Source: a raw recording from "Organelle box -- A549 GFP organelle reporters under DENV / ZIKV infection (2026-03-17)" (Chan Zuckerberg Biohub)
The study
An imaging collection of live A549 human lung adenocarcinoma cells. Each well carries one GFP-tagged marker (NPM1, H2BC21, ACTB, SLC3A2 or G3BP1) and is uninfected (two replicate wells) or infected with dengue or Zika virus.

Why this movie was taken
It is one of 9 dengue fields for G3BP1, all from well C5, not chosen for what it shows; fields of one well may overlap and are not independent replicates. Zika (well D5) and uninfected (wells A5, B5) fields with the same layout and fixed contrast allow comparison. Left: GFP-tagged G3BP1, a stress granule marker, spinning-disk confocal, maximum projection that may not span the whole cell depth, gamma 0.7, brightest parts may saturate. Right: label-free phase of the same field, one plane, reconstructed from brightfield. Only 5 frames, at 0, 6, 12, 18 and 24 h after the first; filming began a few hours after virus was added, dose not given. 0.353 µm per pixel. No channel reports which cells are infected. Cells can move, divide or detach unseen between frames. No correction for bleaching, drift or focus was added.

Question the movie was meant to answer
Do G3BP1 distribution, cell shape or cell number change over 24 h in a dengue-exposed well, and if so, when and in which cells?

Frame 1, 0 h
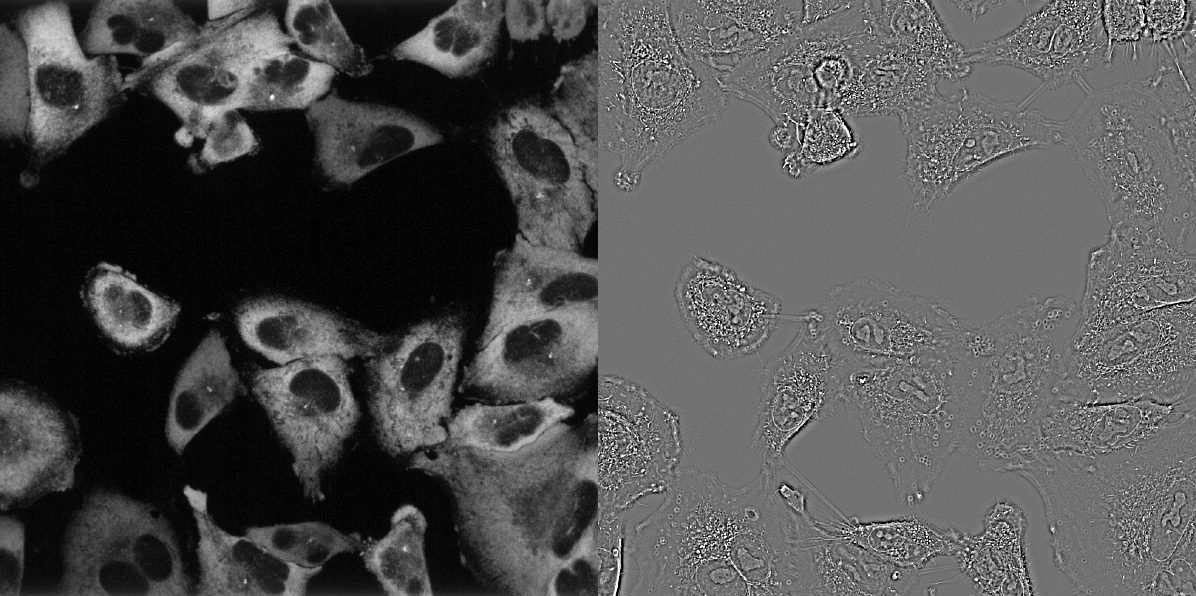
These A549 lung carcinoma cells are keeping G3BP1 dispersed, the state expected when most mRNA is being translated and little free RNA is available to condense it. The tagged protein fills the cytoplasm and is largely excluded from the nuclei, whose nucleoli show in phase. In stressed cells generally, eIF2α phosphorylation stalls initiation, and mRNA leaving the polysomes binds G3BP1 and drives it into micrometre-scale stress granules. Dengue copies its RNA on ER membranes and can trigger this response through PKR, yet flaviviruses often suppress granule assembly, and dengue noncoding RNA has been reported to bind G3BP1. The movie therefore tests whether G3BP1 condenses, stays diffuse or changes in amount, and whether cells survive.

A few hours after virus addition, no cell shows an array of granules. Several carry one or two small bright foci, often beside the nucleus; these could be minor condensates or a perinuclear structure such as the centrosome, and do not by themselves indicate stress. Most cells are spread and attached, with open substrate between them. One compact, blebbing cell below the upper group looks unhealthy, while a rounded pair with retraction fibres at the upper edge may have just divided. Uneven G3BP1 signal between cells probably reflects reporter expression and thickness; infection cannot be assigned.

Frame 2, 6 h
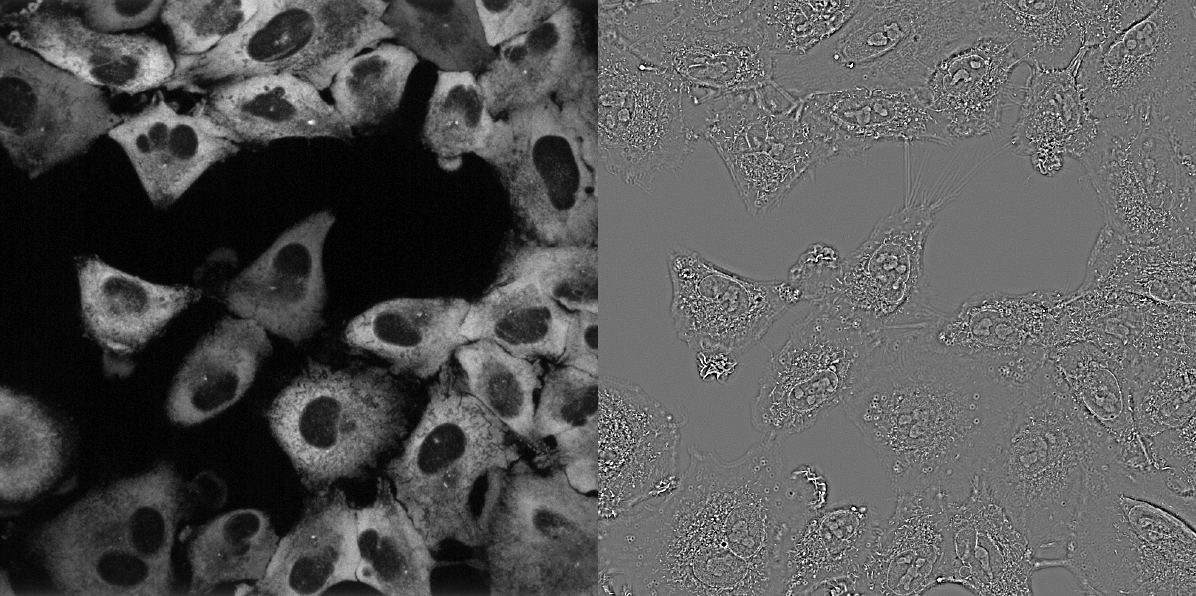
The cells still keep G3BP1 soluble, so this interval gives no sign of a stress granule response: the marker fills the cytoplasm and no cell has an array of granules. That fits ongoing translation, but also virus-suppressed assembly, low infection or a granule episode that came and went between frames. The one or two perinuclear foci remain, some as close pairs in a dimmer patch beside the nucleus, which favours a centrosome-associated structure over stress granules, though this marker cannot prove it.

The cells have mostly moved. A weakly expressing cell, probably the one formerly hanging below the upper group, now sits mid-gap, with fine retraction fibres running back toward that group. The field looks somewhat fuller, through division or immigration. The blebbing cell is no longer where it was, and weakly labelled, granular bodies lie among healthy-looking cells, probably remnants of dead cells. Sporadic death like this cannot be assigned to dengue without the uninfected wells.

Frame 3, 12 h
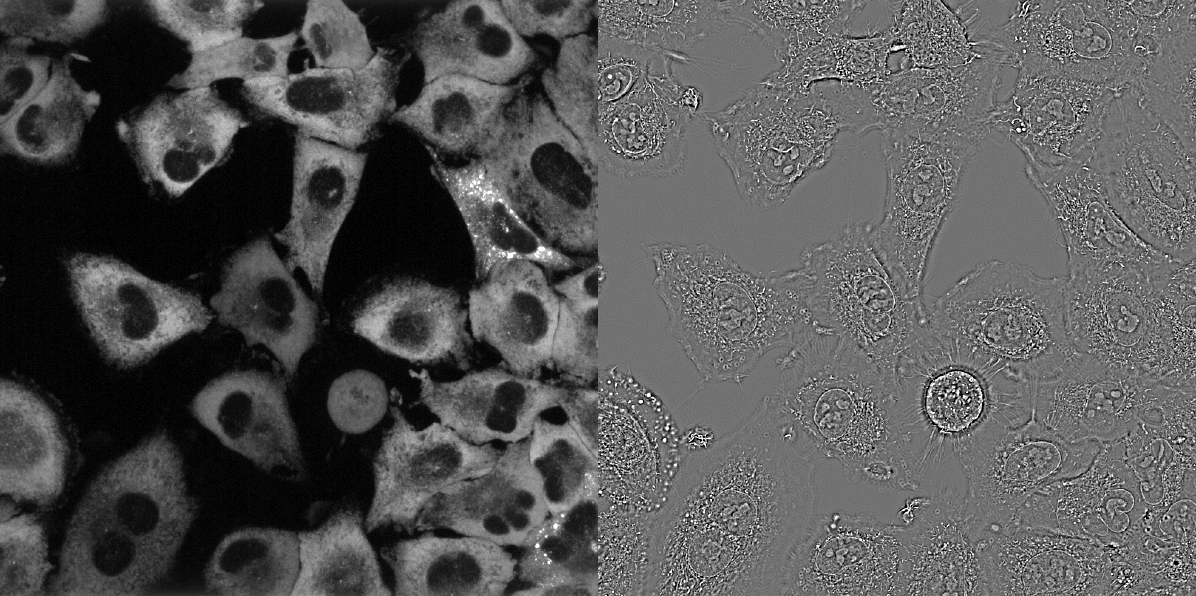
Two cells have now gathered G3BP1 into cytoplasmic granules, the first clear condensation here. In the elongated cell bordering the right side of the gap, many bright puncta of varied size, typically about 1 µm across, stand in dimmer cytoplasm, as expected if a soluble pool condenses. A second cell, at the lower right edge, shows a similar array. Both remain spread and attached, and their immediate neighbours keep G3BP1 diffuse, so the trigger acts cell by cell rather than across the well. Viral double-stranded RNA in a few infected cells is a plausible cause, and lateness fits the time replication needs. It could act through PKR, giving stress granules, or through RNase L, which in A549 cells given synthetic double-stranded RNA blocks stress granules and makes small round G3BP1 bodies instead [PMC7008361]; this marker cannot tell them apart. Diffuse cells may be uninfected or suppressing assembly.

Division continues: a rounded cell anchored by radial retraction fibres has G3BP1 throughout, without a nuclear void, so its envelope has probably broken down in mitosis. Neighbours have migrated into the gap and bridged it.

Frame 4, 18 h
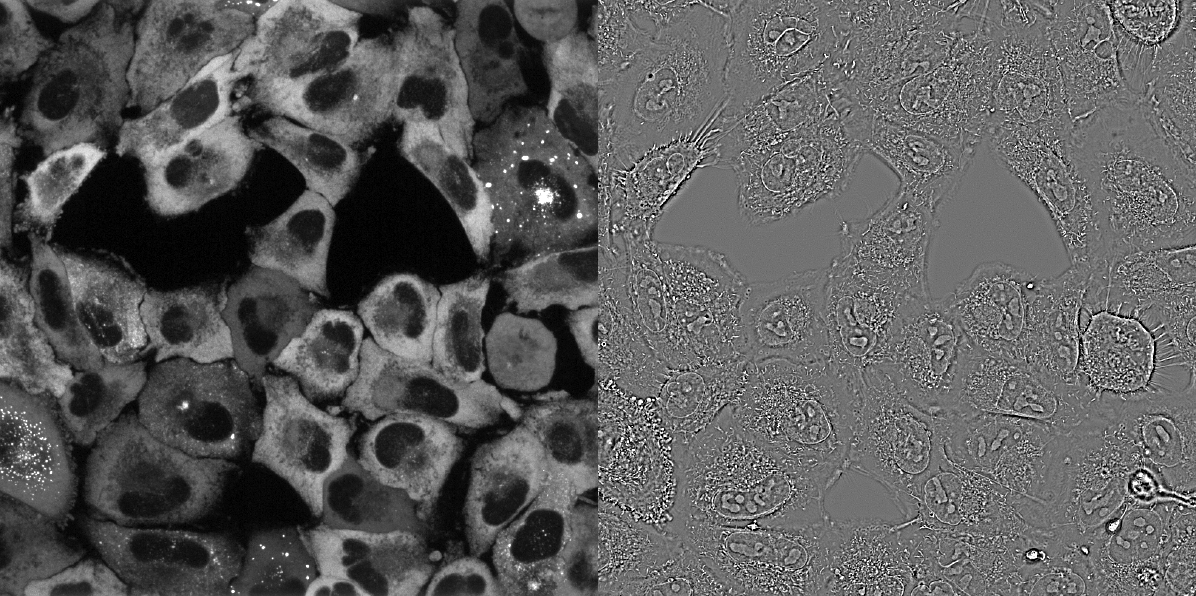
G3BP1 condensation is spreading to more cells: about eight now carry granules, some only fine ones, against two at 12 h, while most neighbours stay diffuse. The large cell at the left edge, apparently the same one that was nearly smooth at 12 h, has gathered G3BP1 into dozens of granules about 1 µm across over its centre. The broad, weakly labelled cell right of the gap, probably the large diffuse neighbour of the 12 h granule cell, has scattered puncta plus a large juxtanuclear cluster, possibly formed as granules fused or were carried inward along microtubules. Staggered onset fits viral RNA reaching a sensing threshold at different times in different cells, though infection remains unproven, and small round puncta like these suit RNase L bodies as well as stress granules.

The elongated cell bordering the gap is now diffuse. If it is the 12 h granule cell, its granules dissolved, as in the cycling reported for hepatitis C virus [PMC4996823]; six-hour sampling leaves its identity uncertain.

The population is still growing and closing the gap. Two cells are rounded with no nuclear void, and the one at the top edge has a dark central bar, probably a metaphase plate. A refractile body at lower right suggests only isolated death.

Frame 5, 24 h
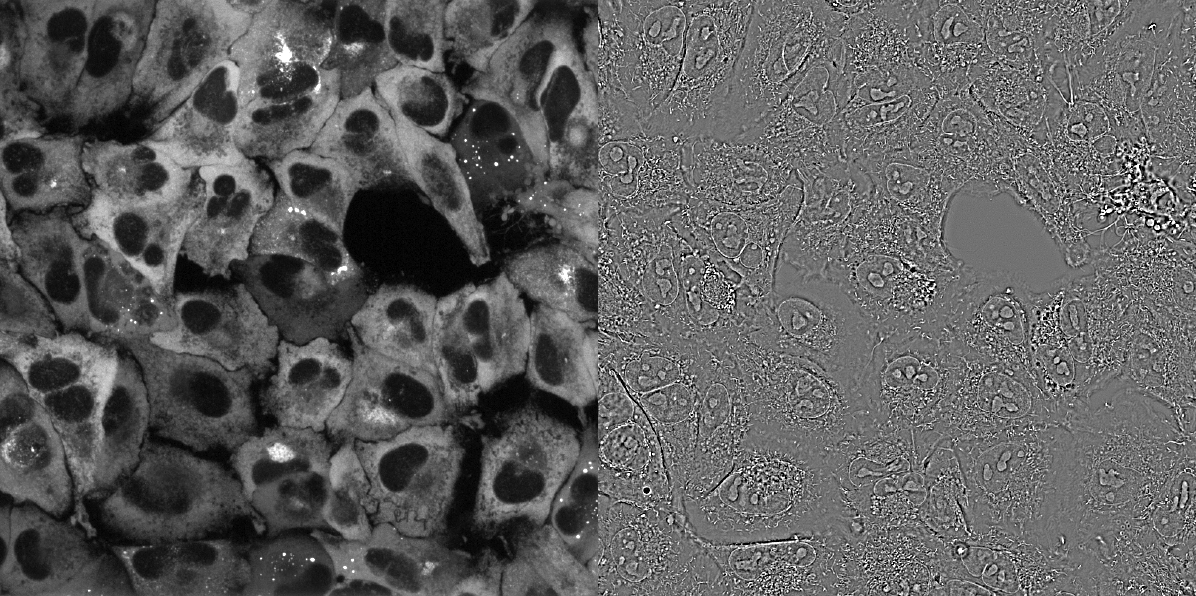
The G3BP1 response now involves roughly a dozen or more cells, still a minority, and takes two forms. At least five cells hold dense clusters or irregular masses beside the nucleus, up to about 8 µm across; those in the upper group and at lower centre lie in areas without such clusters at 18 h. Others keep scattered round puncta, and a cell beside the remaining gap has compact clumps plus fine puncta. The left-edge cell, apparently the same one, has exchanged its dozens of granules for a smaller group beside its nucleus. Granule fusion and microtubule transport could produce this, but aggregated tagged protein or autophagic capture is also possible. Neighbours remain diffuse, keeping the response cell-autonomous; viral RNA sensing through PKR or RNase L remains plausible but unproven.

Where the weakly labelled granule cell lay at 18 h, phase shows a granular, refractile body over a nearly dark patch of marker, so that cell has probably died. The weak cell with puncta beside it has a small satellite nucleus, like the diffuse weak cell just above at 18 h, and has probably moved down and condensed G3BP1 since.

The survivors have almost closed the gap, and the earlier rounded cells are no longer evident, consistent with respreading after mitosis. Over 24 h, late condensation in scattered cells accompanies population growth, not widespread death.

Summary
G3BP1 stays soluble while mRNA is busy in translation. When initiation stalls, released mRNA binds G3BP1 and the two condense into stress granules. At 0 and 6 h the A549 cells kept G3BP1 diffuse in the cytoplasm, apart from one or two perinuclear foci in some cells, which uninfected cells also have. By 12 h two cells had assembled arrays of granules, by 18 h about eight had condensates, and by 24 h a dozen or more, some with dense juxtanuclear masses. Neighbours stayed diffuse, so the trigger acted cell by cell. Viral RNA sensing is a plausible trigger, through PKR (stress granules) or RNase L, which dengue often activates in A549 cells [PMC8177694] and which, in A549 cells given synthetic double-stranded RNA, makes small G3BP1 bodies instead of stress granules [PMC7008361]. Diffuse cells may be uninfected, or infected but suppressing assembly, as reported for dengue in other cells [PMC5225315]. None of this was measured here. Meanwhile the population grew: cells rounded up at 12 and 18 h, probably in mitosis, and migrating cells nearly closed the open substrate by 24 h. Death stayed sporadic: a blebbing cell at 0 h, remnants at 6 h and refractile bodies at 18 and 24 h, the last probably a cell that had carried granules.

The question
Yes for distribution: G3BP1 is diffuse at 0 and 6 h, condenses in two cells at 12 h, and condenses in a growing minority at 18 and 24 h. Onset therefore falls between 6 and 12 h of filming, though a brief earlier episode could be missed. Three uninfected fields from two wells show no such arrays or masses, while a second dengue field develops them by 18 h and a Zika field shows them in several cells by 12 h, with more dying cells by 24 h. This ties the response to virus exposure, within one well per virus. Granule cells mostly stay spread, so condensation brings no consistent shape change. Cell number rises from under 30 to over 40, including any immigration, without widespread death; uninfected fields fill in too. Which cells are infected, and so whether granule cells are the infected ones, needs an infection marker.

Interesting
1. Condensates at 24 h include irregular juxtanuclear masses beside cells with scattered round puncta. The masses could be granules gathered along microtubules, or aggregates held for autophagy; the small puncta could be RNase L bodies rather than stress granules. The left-edge cell seems to pass from scattered to juxtanuclear between 18 and 24 h, but only two frames show it. TIA1 and poly(A) RNA staining, RNase L and PKR knockouts, and nocodazole would separate these.

2. The elongated cell beside the gap had granules at 12 h, while a similarly placed cell was diffuse at 18 h. Granules may dissolve and re-form, so single frames would undercount responders. Confidence is low because identity is uncertain; imaging every 10 minutes would test it.

3. The large left-edge cell had a rim of round, refractile vesicles in phase at 12 h, and the apparently same cell had many granules at 18 h. The vesicles are not a reliable forerunner, because a large uninfected cell had a similar rim at 0 and 12 h while its G3BP1 stayed diffuse. Large, flat cells may simply carry such vesicles. Lipid and endolysosomal dyes, with dengue NS3 or dsRNA staining, would test any link.

